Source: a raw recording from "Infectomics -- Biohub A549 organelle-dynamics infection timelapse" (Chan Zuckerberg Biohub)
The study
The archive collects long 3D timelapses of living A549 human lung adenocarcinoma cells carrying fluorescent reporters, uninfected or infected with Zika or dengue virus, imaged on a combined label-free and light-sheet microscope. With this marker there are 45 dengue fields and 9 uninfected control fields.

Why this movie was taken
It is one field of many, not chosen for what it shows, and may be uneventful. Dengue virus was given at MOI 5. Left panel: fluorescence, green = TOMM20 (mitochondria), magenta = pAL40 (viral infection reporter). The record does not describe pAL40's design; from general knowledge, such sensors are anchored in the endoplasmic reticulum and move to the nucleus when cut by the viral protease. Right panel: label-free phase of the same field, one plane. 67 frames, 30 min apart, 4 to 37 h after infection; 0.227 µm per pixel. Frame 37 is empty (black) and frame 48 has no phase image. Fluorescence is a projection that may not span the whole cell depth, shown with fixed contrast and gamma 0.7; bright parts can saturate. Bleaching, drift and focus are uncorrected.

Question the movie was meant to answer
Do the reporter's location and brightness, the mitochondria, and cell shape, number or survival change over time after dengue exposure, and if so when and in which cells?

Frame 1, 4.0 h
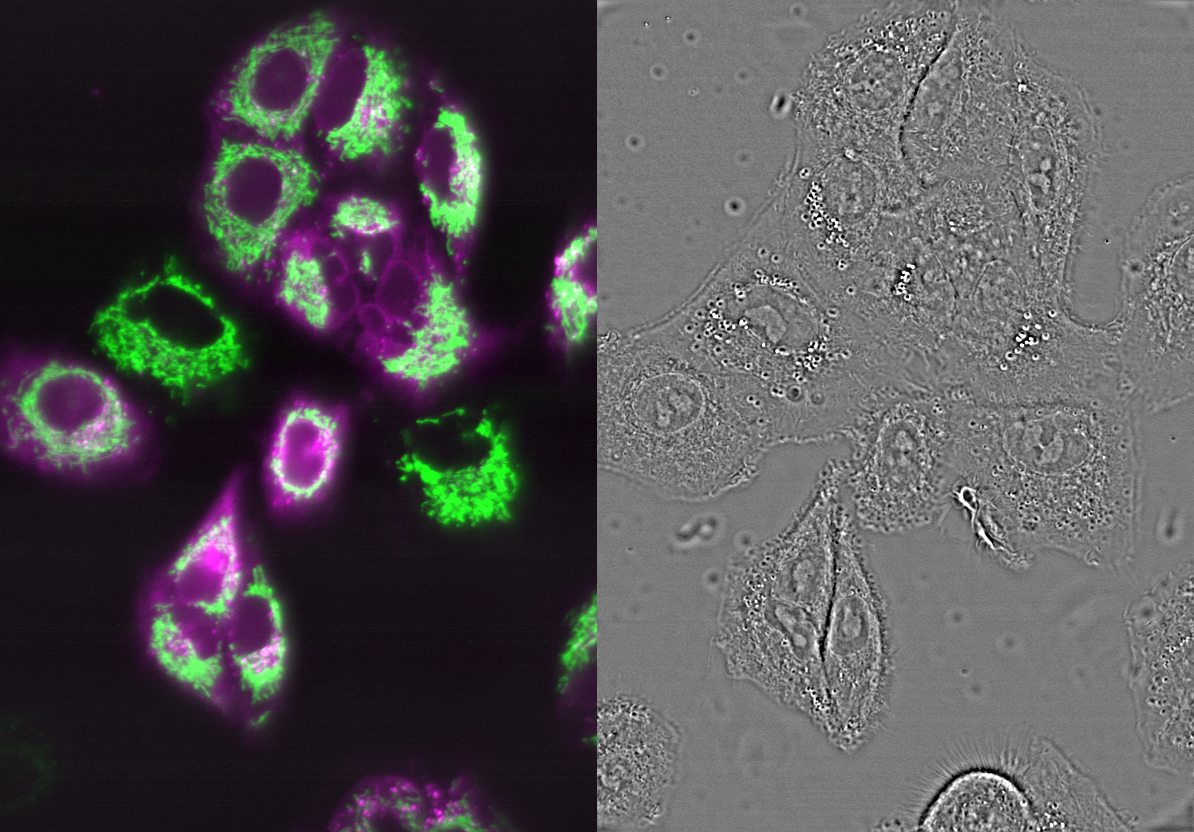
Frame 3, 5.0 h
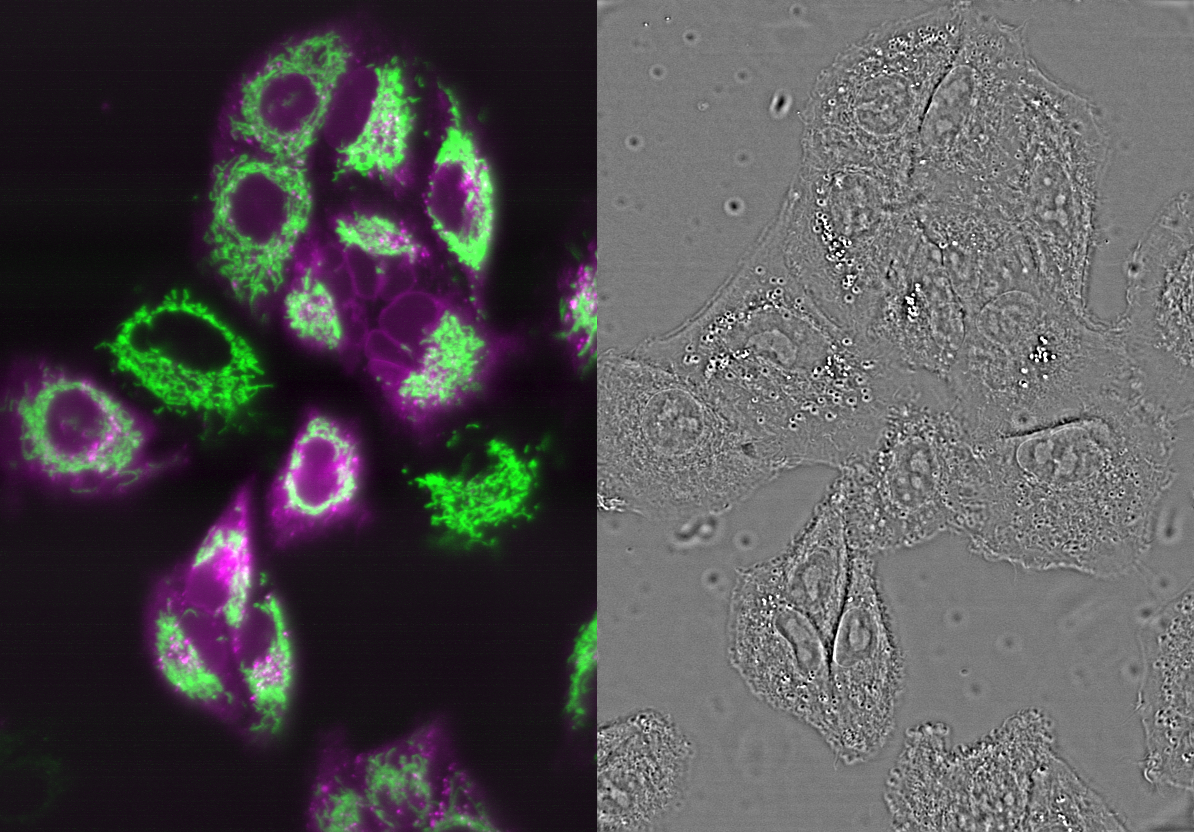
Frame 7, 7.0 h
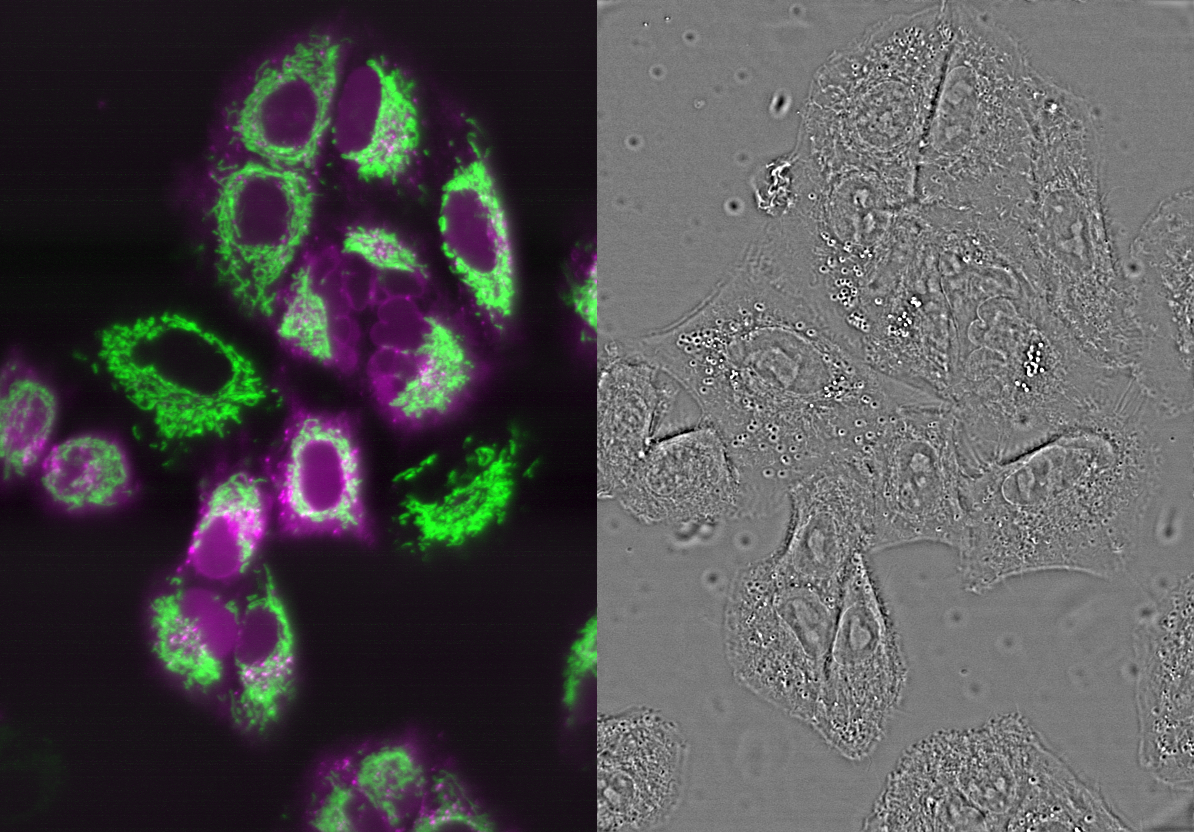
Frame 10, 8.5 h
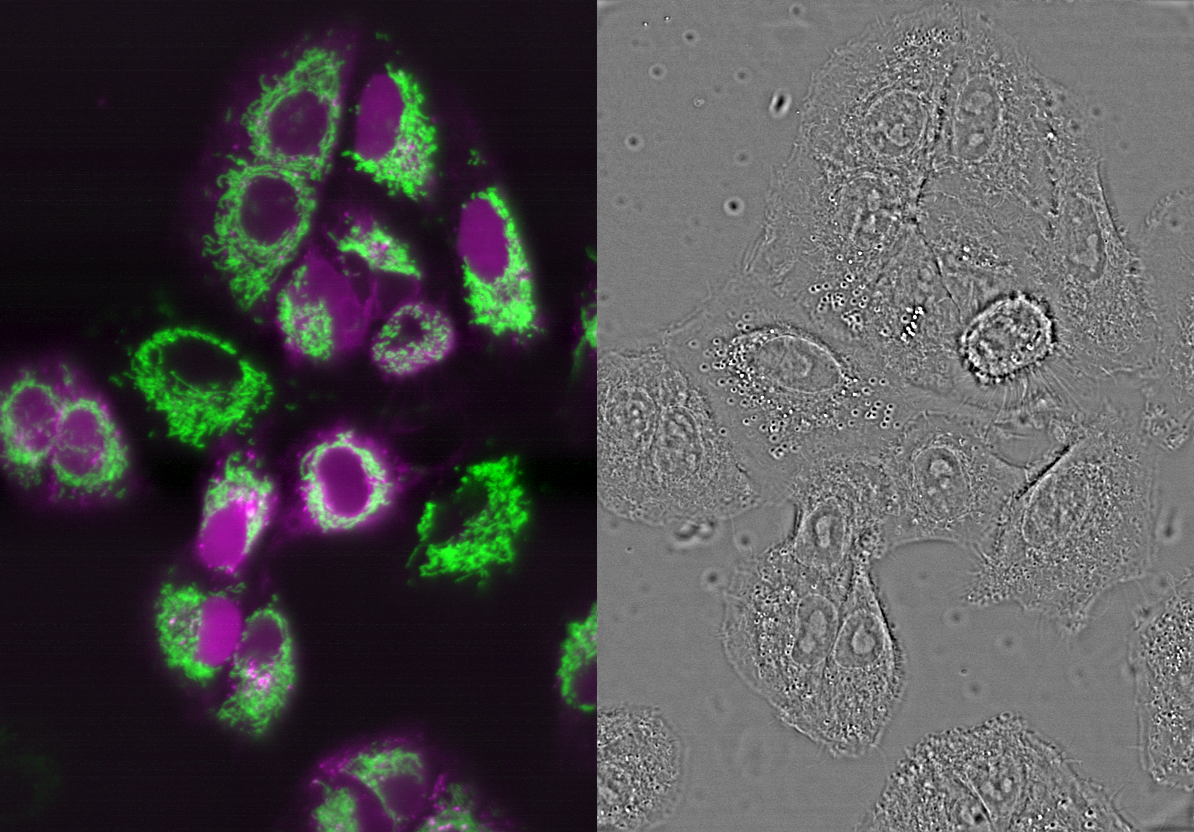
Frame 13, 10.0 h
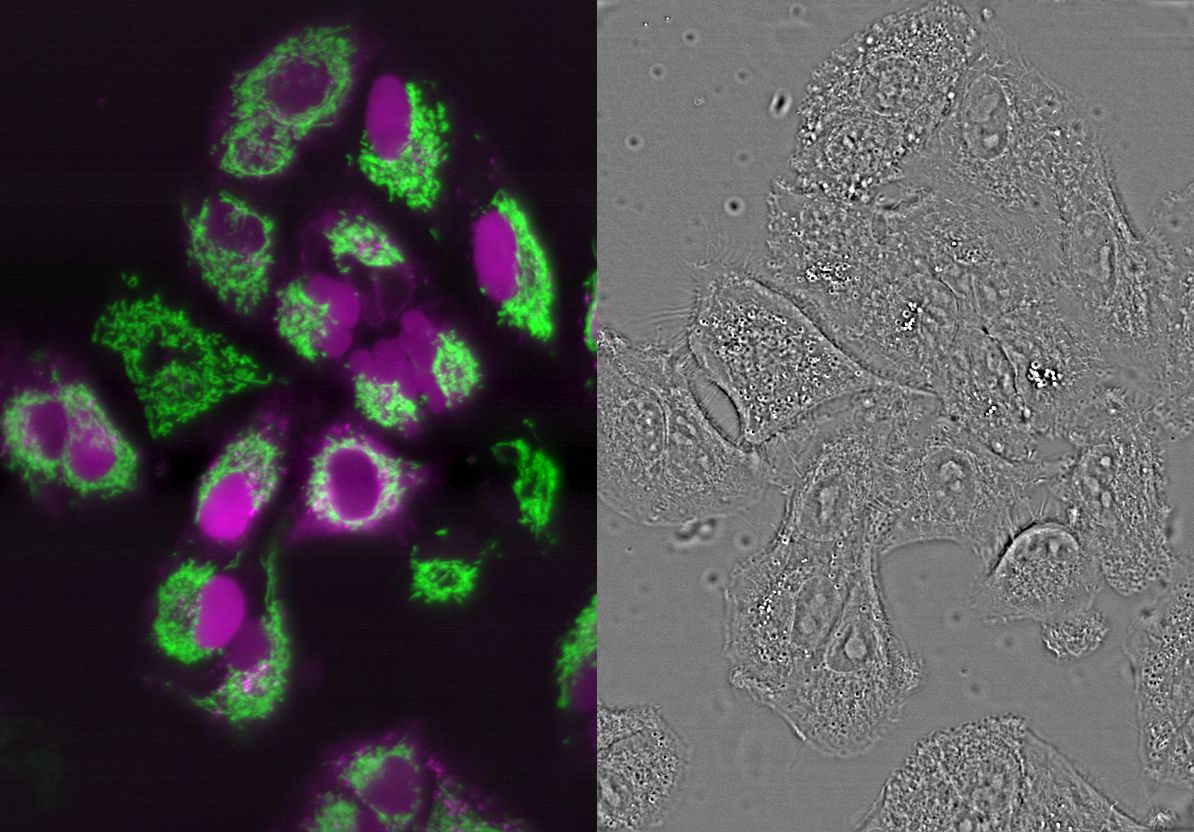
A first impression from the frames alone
One interior cell resists reporter conversion for 33 h, and mitosis tests its sensor. Frames: this cell shows only pAL40 rims while touching neighbours fill their nuclei. It divides at 31.5-32 h and its daughters still keep pAL40 mostly outside the nucleus at 37 h. Strong responders refill within about an hour. Knowledge: membrane-anchored sensor cannot refill a nucleus after envelope reassembly. Inference: mitosis mixes the cell and exposes how much sensor is cut. The cell may be uninfected, abortively infected or innately protected despite MOI 5.

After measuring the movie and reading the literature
A few dengue-exposed cells never trip the sensor
In a dengue-treated culture where most cells' infection sensor moved into the nucleus, one cell kept it outside for the whole 33-hour film, divided, and its two daughters also stayed unconverted for the remaining five hours; other late unconverted cells were seen in each of three other dengue fields, but why is untested.

Untested first: no viral protein, RNA or interferon marker was imaged, the sensor was not checked in this lineage, and shared fate of daughters was not compared with chance. So the cause stays open.

Dengue's protease is thought to free such reporters from the endoplasmic reticulum (general knowledge; pAL40's design is not in the record), after which the nucleus fills. One cell inside a touching group does not fill. Its lobed nucleus is outlined by reporter and stays dark from 4 to 31 h. Nuclear signal falls from about 134 to 46 units while the left neighbour rises from 123 to 519 by 12.5 h and the right neighbour's daughters reach 447 and 586. Nucleus/cytoplasm rises from 0.25 to at most 0.56, as cytoplasm fades.

At 31.5-32 h it rounds and divides, in fluorescence and phase. The chromosome zone is a dark hole. By 32.5 h both daughters have rimmed, dark nuclei, with ratios 0.22-0.46 from 32.5 to 37 h. Converted cells behave oppositely in 3 of 3 divisions: reporter spreads through the mitotic cell and refills the nuclei within 0.5-1 h (one measured, ratio 26, 1.6, 21). The one control division followed also leaves a dark hole and unfilled daughters, ratios 0.45-0.79.

Late unconverted cells occur in 3 of 3 other dengue fields. In B4 one divides at about 18.5 h and both daughters stay unconverted by eye, though one late ratio is 0.82 on weak signal. Together that is 2 of 2 late unconverted divisions noticed and 4 of 4 daughters. It is not a rule: unconverted cells dividing early, in the main movie (about 9.5 h) and A4 (about 8.5 h), had daughters that then converted. Two control fields, both from one well, show no strongly filled nuclei on the sheets viewed.

Seen, then, is the absence of a detectable freed reporter pool before, during and after division. Non-infection by chance or uneven delivery is the simplest cause; subthreshold, aborted or innately blocked infection, and an uncleavable sensor, remain. Cytoplasmic reporter fell about fivefold against about twofold in controls, leaving slight cleavage possible. Projection haze would brighten, not darken, the nucleus, so display is an unlikely source.

The nearest paper opened, PMC9640912, films a similar reporter; PMC5826272 documents strong cell-to-cell variation in dengue load. What is left as new is only the follow-through of two unconverted lineages across mitosis. NS3, dsRNA and interferon-response staining with lineages traced over all 45 dengue fields would decide.

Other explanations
(a) Uncleavable sensor or one lacking a working import signal in this lineage: about 0.15. For: expression in the line is mixed, with TOMM20-bright cells showing little reporter. Against: normal rim/ER pattern; similar lobed neighbours convert, but kinship is not established. Mitosis does not exclude this. 
(b) Innate protection or abortive infection: about 0.15, inside the 0.75 group. For: interferon strongly restricts Zika in A549 (PMC7290589, abstract only). Against: touching neighbours convert by 8.5-10 h, early for a paracrine response sparing one cell. No ISG marker. 
(c) Partial cleavage hidden by reporter loss: about 0.07. For: cytoplasm fell about 5-fold (532 -> 104) against 2.2- and 2.3-fold in two control-field masks (240 -> 111; 263 -> 112). Against: the first region sits on bright puncta; cytoplasm is 155-214 in the daughters at 32.5-33.5 h; nuclei do not gain. 
(d) Display, projection, focus or bleaching artefact: about 0.03. Projection haze can add signal to a nucleus but not remove it; rims are sharp, and filled neighbours sit beside it. Fixed contrast and clipping affect only bright nuclei. A projection that misses part of the depth could miss reporter elsewhere but would have to miss it in several lobes, in mitosis and in two daughters.

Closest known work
Nearest opened: PMC9640912 (passages), FlavER, an ER-anchored fluorescent-NLS dengue reporter filmed in U2OS at MOI 10 for 20 h, translocation from about 8 h. Same: principle and onset. Differs: no unconverted cells or divisions followed in the passages read. 
PMC5826272 (opened, passages): single-cell RNA of dengue in Huh7 at MOI 1 and 10; extreme variation in viral RNA; bystanders at 4 and 12 h, no uninfected cells recovered late; no clear early cell-cycle effect. Same: heterogeneity. Differs: other cell line, snapshots; late sensor-negative cells here need not be RNA-negative. 
Seen only as search abstracts: PMC5850402 (live Zika reporter cells), PMC7290589 (interferon and Zika in A549), PMC6039982 (A549 pedigrees under a toxin). 
Left as new: only that unconverted cells were followed through mitosis (2 late divisions, 4 daughters).

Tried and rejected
Focus/haze artefact: unlikely given sharp rims and phase. Slow rising conversion: not seen. Uniqueness of the cell: rejected by B4, A4, A3. Mitosis as proof of no infection: rejected, since an uncleavable sensor looks the same. Clonal argument from lobed nuclei: not used, as lobed nuclei occur in other fields. 
Measurements against the reading: N/C doubles from 0.25 to 0.45-0.56 before division; cytoplasm falls 5-fold against about 2-fold in controls; B4 at 37 h gives N/C 0.82 with weak signal (32 vs 39), one daughter only, above the control range by number though dark by eye; B4 earlier values are 0.45, 0.42, 0.57; early unconverted divisions in main and A4 gave converting daughters, so being unconverted at mitosis does not by itself predict staying so. No formal frequency of unconverted cells was counted and no test of daughters' fate against chance was made.

